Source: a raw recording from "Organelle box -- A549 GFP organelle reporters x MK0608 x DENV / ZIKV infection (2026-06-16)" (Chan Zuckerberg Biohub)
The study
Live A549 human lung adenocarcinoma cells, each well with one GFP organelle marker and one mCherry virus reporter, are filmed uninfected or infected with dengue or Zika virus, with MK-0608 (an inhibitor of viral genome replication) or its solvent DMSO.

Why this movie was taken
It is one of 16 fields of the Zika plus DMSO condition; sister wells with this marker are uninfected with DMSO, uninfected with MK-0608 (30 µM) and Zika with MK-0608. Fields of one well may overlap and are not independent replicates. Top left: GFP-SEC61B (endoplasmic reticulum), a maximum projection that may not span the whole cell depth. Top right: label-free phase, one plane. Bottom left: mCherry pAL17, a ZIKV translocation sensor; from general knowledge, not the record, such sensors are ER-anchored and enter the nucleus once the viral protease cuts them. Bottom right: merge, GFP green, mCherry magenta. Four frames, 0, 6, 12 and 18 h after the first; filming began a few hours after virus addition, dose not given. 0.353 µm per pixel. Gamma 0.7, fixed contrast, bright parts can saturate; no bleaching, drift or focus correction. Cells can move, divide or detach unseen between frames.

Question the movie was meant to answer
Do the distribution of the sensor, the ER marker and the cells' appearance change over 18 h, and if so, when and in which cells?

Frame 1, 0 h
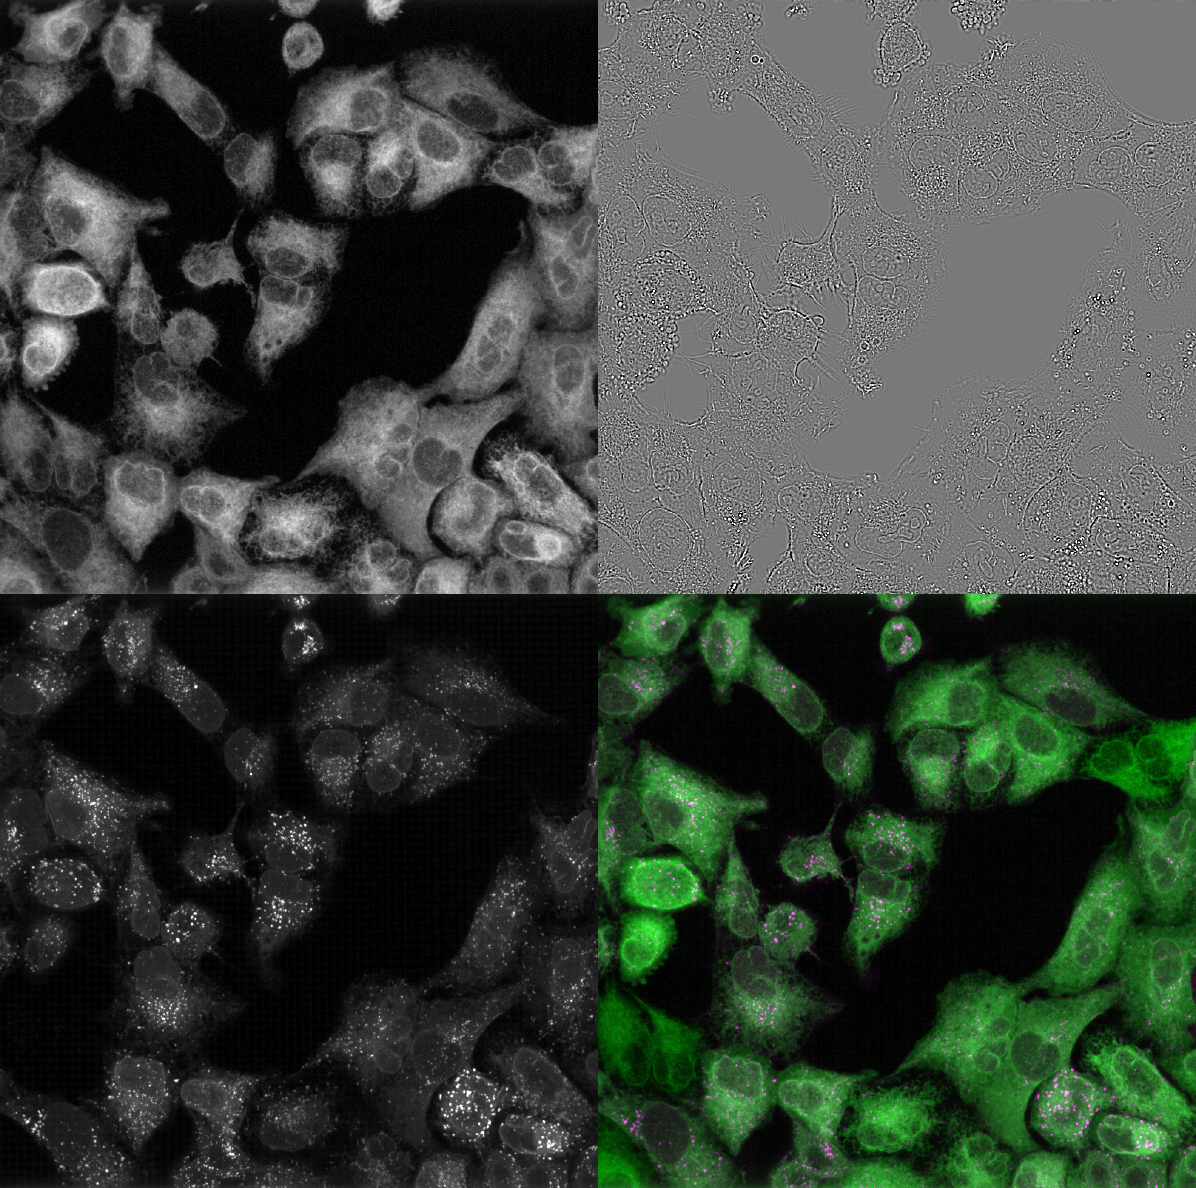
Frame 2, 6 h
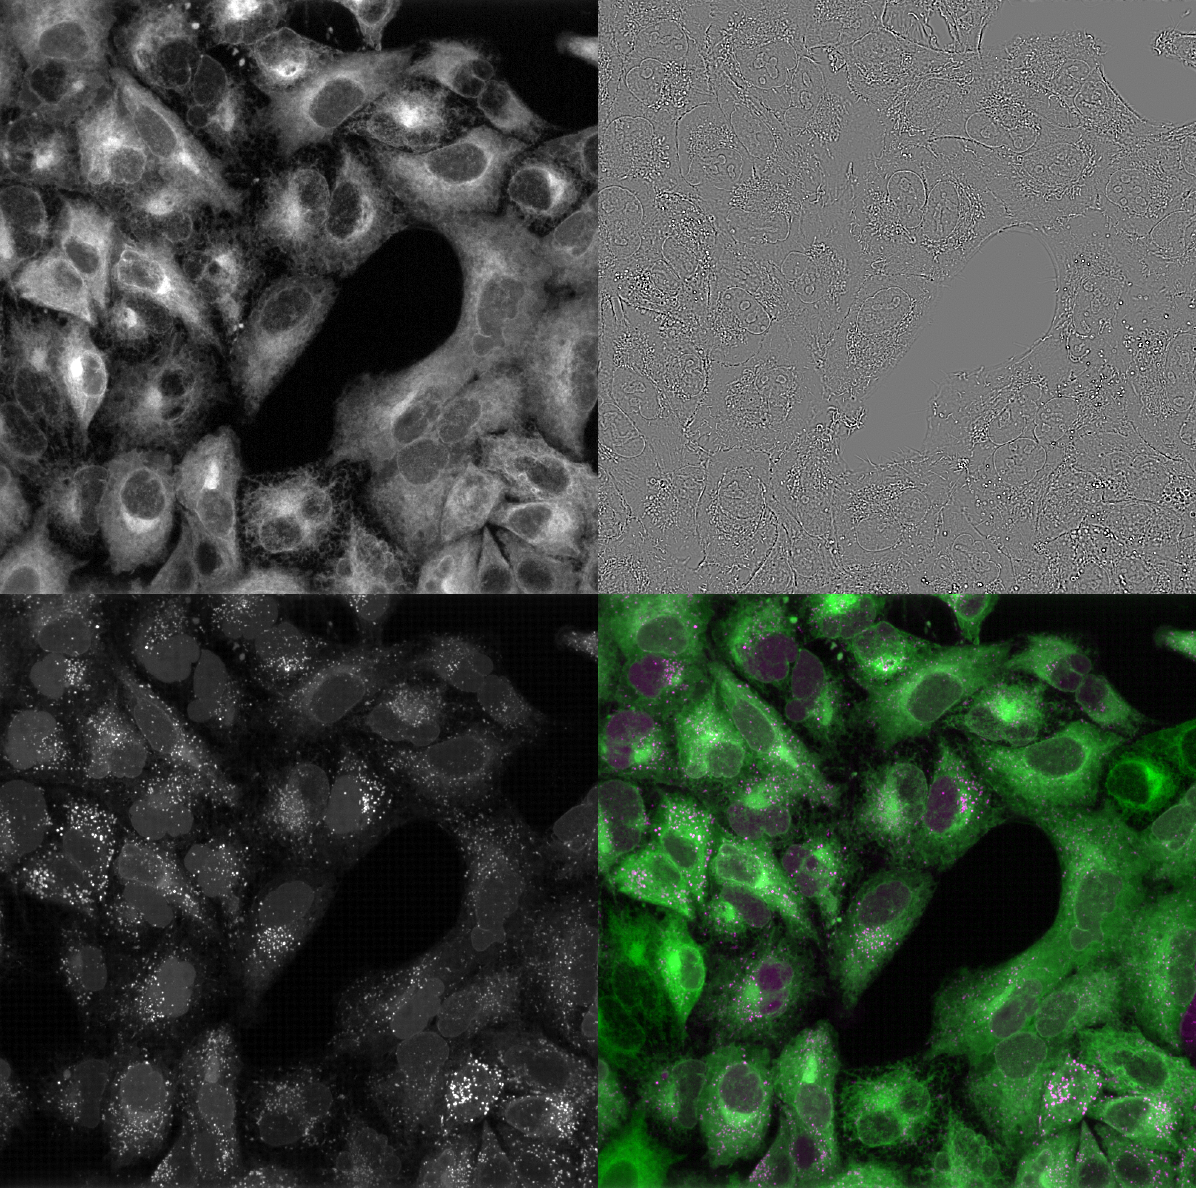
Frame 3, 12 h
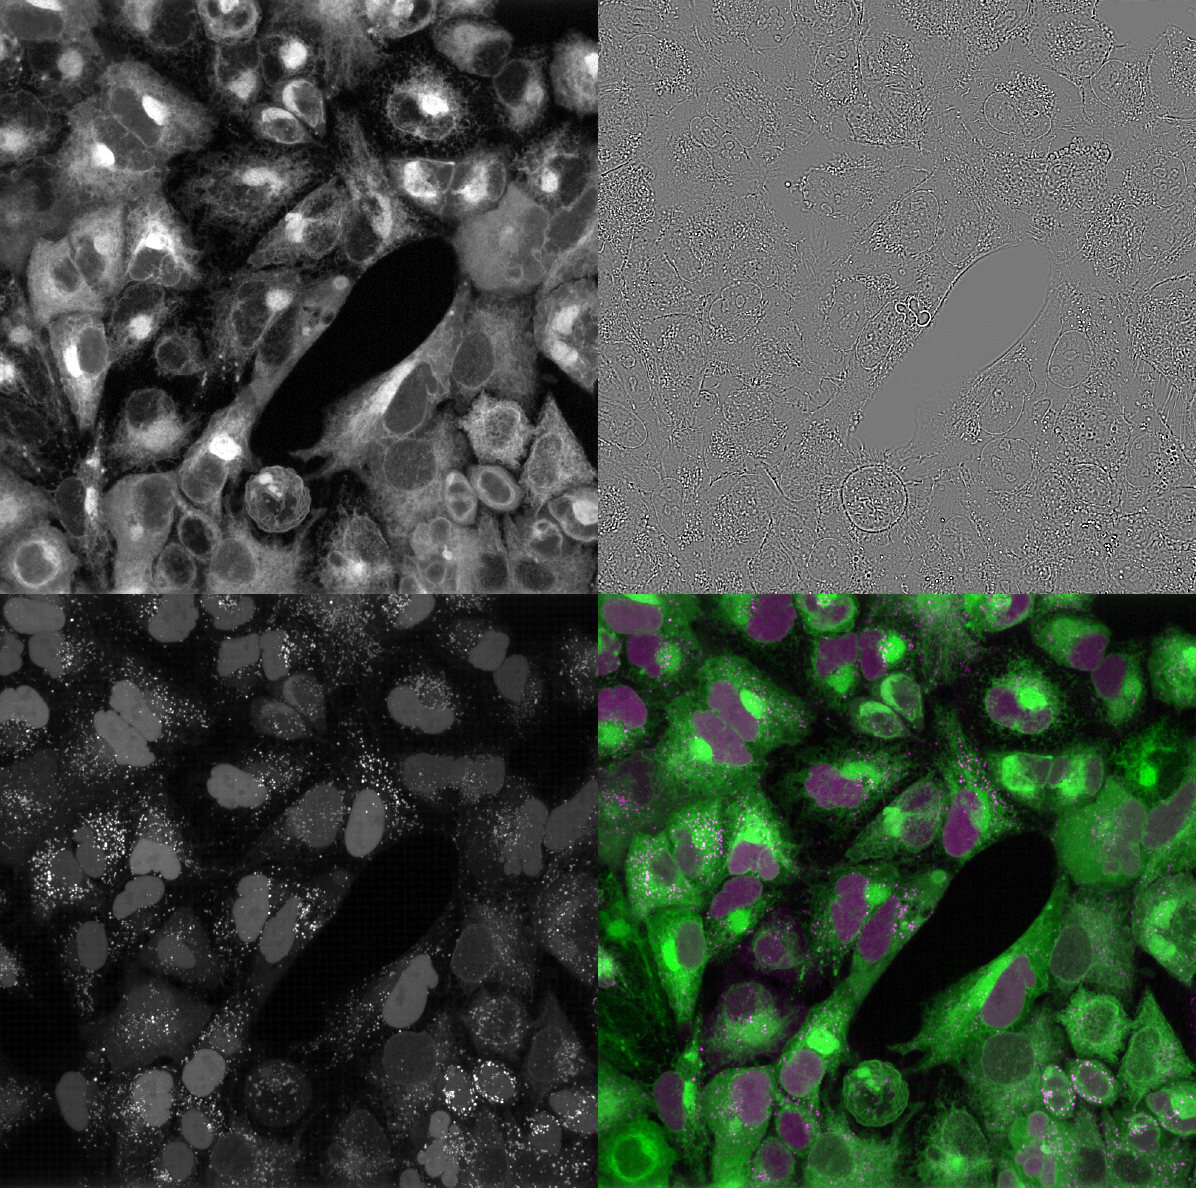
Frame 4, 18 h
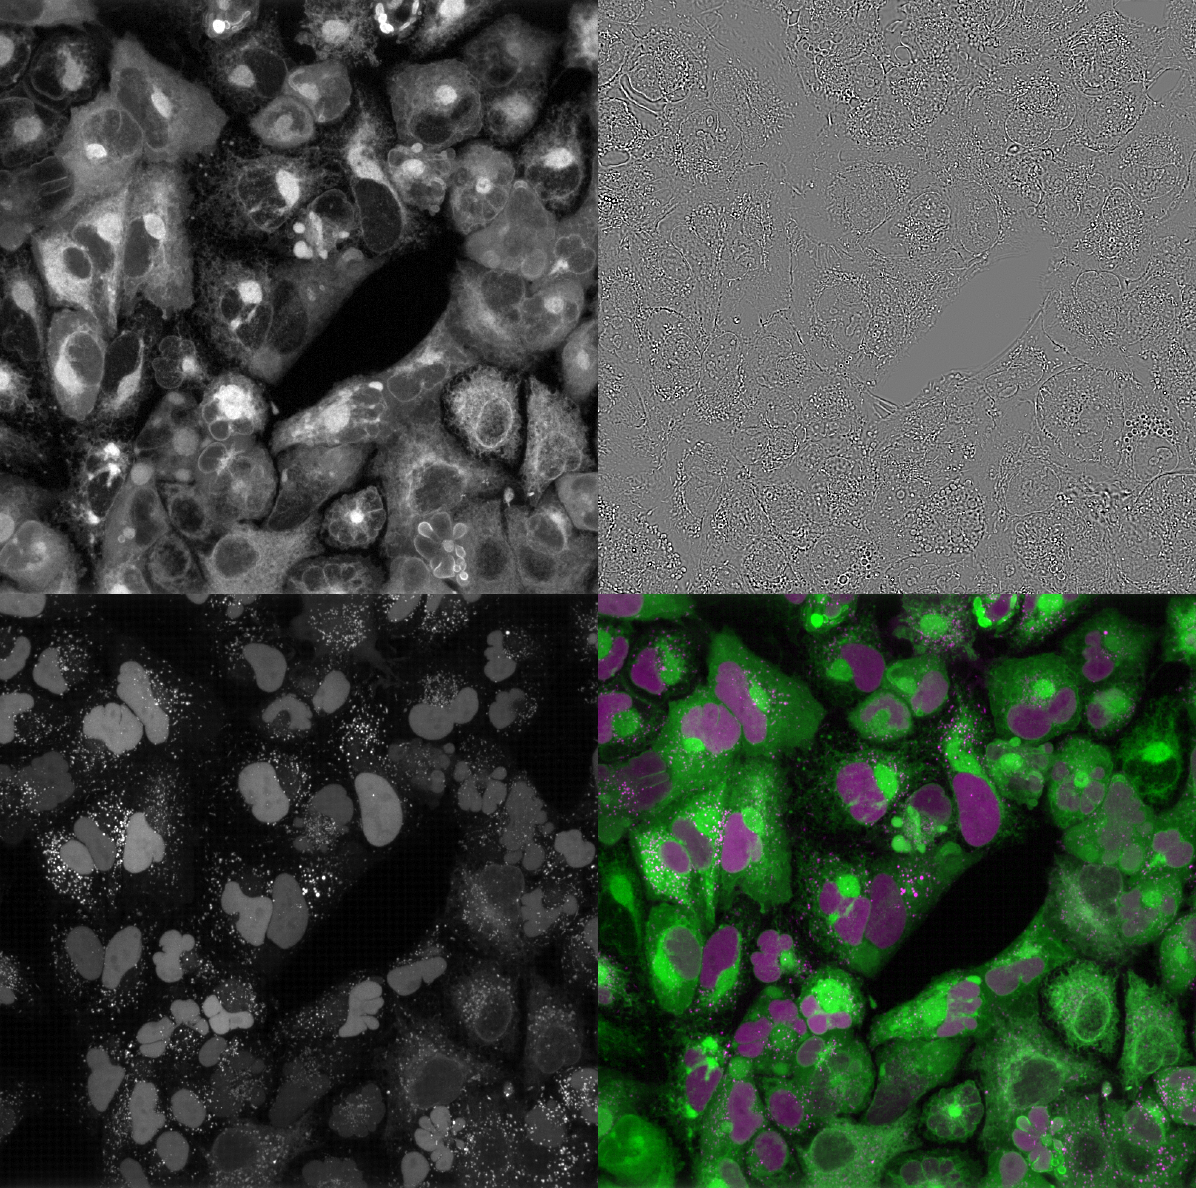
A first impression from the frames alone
Nuclear envelope folds appear to come before petal-like nuclear lobing around a compact ER body. Frames: at 12 h several mCherry-filled nuclei beside a dense SEC61B body are indented or crossed by thin SEC61B lines. At 18 h, cells in about the same places have nuclei deeply cleft or divided into lobes around that body, and mCherry stays inside the lobes. Knowledge: Zika gathers remodelled ER next to the nucleus, and the outer nuclear envelope is continuous with the ER. Inference: the envelope may be progressively drawn or pressed toward the ER body in interphase, which would make lobing a mechanical result of ER remodelling and not only of failed division. Six-hour gaps leave room for an unseen division, and some uninfected A549 nuclei are lobed.

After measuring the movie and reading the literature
Zika ER bodies dent nuclei; petal sequence unproven
In Zika-infected lung cells, dented nuclei touching a compact mass of internal membrane mostly have the dent facing it (45 of 72 pooled over three fields, but only 6 of 14 in this movie), and the frames do not show that dents generally grow into petal-shaped nuclei.

The tests that matter most came out against the proposed sequence or could not be run. Over 44 nuclei linked from 12 to 18 h in three Zika fields, convexity fell in 14 and rose in 15; among 21 size-consistent nuclei touching an ER body it fell in 7 and rose in 5, no different from the rest. Linking is imperfect, so a minority effect remains possible. An uninfected control for dent direction failed its own positive control, so infection-specificity is untested. Unseen division between frames, and force, cannot be tested here.

What is seen: Zika gathers ER into a dense body beside the nucleus in all three Zika+DMSO fields, later and weaker in the MK-0608 field, and in neither uninfected field. Dents of nuclei touching a body point towards it in 45 of 72 nucleus-frames, where chance gives a third. The masks used mCherry alone, so bright projected ER could not carve the dent. The bias comes from C4_3 (23/33) and C4_12 (16/25); in the movie in question it is 6 of 14, near chance. All three fields are one well and may overlap.

By eye, one cell up and left of the gap goes from a shallow dent to two lobes with ER strands in the cleft. The named wrinkled nucleus stays one dented nucleus. Others reached petals differently: one was compact without an obvious ER body, one already lobed, one notched away from the ER. In two cases lobed nuclei stand where a division probably occurred: a mirror-image pair in the main movie and a round cell in C4_3. Lobed nuclei also exist at 0 h and in uninfected fields. GFP is a maximum projection, so strands may lie over rather than inside a nucleus, and touching nuclei can look like lobes.

The best account is mixed: an ER body with a facing dent, on top of baseline lobing and abnormal mitotic exit, with interphase cleaving in perhaps a few cells. Whether the body dents the nucleus or settles into an existing hollow is undecided.

The nearest paper opened already describes bean-shaped nuclei beside the Zika ER compartment (PMC8699624). Another reports Zika multilobed nuclei in neural progenitors from faulty mitosis (PMC9093132). What is left is a description: petal nuclei around the ER body in live A549 cells, and one candidate dent-to-lobe cell. The record says nothing on it. Minutes-scale imaging with DNA and tubulin labels, and a division block, would decide.

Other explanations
A. Interphase mechanical lobing as the main route (the reader's). For: 45/72 orientation, one dent-to-lobe cell, strands in clefts. Against: 14 down versus 15 up in 44, no effect of touching a body (7 of 21 down), 6/14 in the main movie, counterexamples. About 12%.
B. Abnormal mitosis or mitotic catastrophe as the main route to petals. For: two likely division cases; published in neural progenitors with CDK-inhibitor rescue. Against: only two cases, no DNA or tubulin label, that paper saw little in other lines. About 15%.
C. Baseline lobing, the body settling at the centrosome in an existing hollow. For: lobed nuclei at 0 h and in uninfected fields; orientation alone cannot exclude it. Against: rosettes centred on a bright focus were not noticed in uninfected fields (unblinded). About 10% as sole cause.
D. Late cell death or vacuolation near 18 h rosettes (blebs, SEC61B-rimmed vesicles). Against: lobed nuclei keep mCherry. Minor, 2%.
E. Projection, merging of touching nuclei, or mask error. GFP is a maximum projection, so strands 'in' a nucleus may lie above or below it; touching nuclei can pass for lobes. Against: orientation holds in mCherry-only masks. About 1% as the whole explanation, but it can account for some individual cases.

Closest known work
Nearest: PMC8699624 (opened, passages): compact ZIKV ER viroplasm with the nucleus 'typically distorted into a concave bean-like shape' at 24 h in SNB19 cells; the few mitoses seen looked normal. Same: dent facing the body. Differs: no petals or dent-to-lobe sequence in the passages read. Text and Figure 1 caption suggest the figure shows the bean shape.
PMC9093132 (opened, passages): ZIKV multilobed nuclei, micronuclei and bridges in neural progenitors, about 60-70% down to 10-15% with roscovitine, assigned to mitotic catastrophe; little in U-2 OS, Vero, HEK293. Same: multilobed nuclei. Differs: cell type, mitotic cause; the drug also delayed infection.
PMC5303270 (opened, passages): ZIKV extra centriolar foci and multipolar spindles in HeLa.
PMC13517270 (opened, passages): toroidal ER compartment around the centrosome; NS3 alone makes a similar one.
PMC10754076 (opened, passages): live formation of perinuclear ER compartments; searched nuclear-deformation words gave no match.
PMC13288479 (opened by word search): one-sided aggresomes in WNV/ZIKV A549; no match for nuclear-shape words.
PMC10766649 (opened by word search): SUN2 in flavivirus replication; no nuclear-shape match.
PMC3447744 (abstract): HCMV kidney-shaped nucleus. PMC4350100 (abstract): lobulation after mitotic exit.
Left as new: petal nuclei centred on the ER body in live A549, as description, and one candidate dent-to-lobe cell.

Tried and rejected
First mCherry segmentation caught puncta and missed dim nuclei; its solidity values are discarded. First direction test used a GFP ratio mask that could carve false dents; replaced by a capped mask and then an mCherry-only mask, which agree. Uninfected control by GFP-dark masks failed its positive control. Near/far solidity at one time was inconsistent. Eye scoring was unblinded. Tests that cannot be run here: division between frames, tubulin, lamin or DNA behaviour, force.

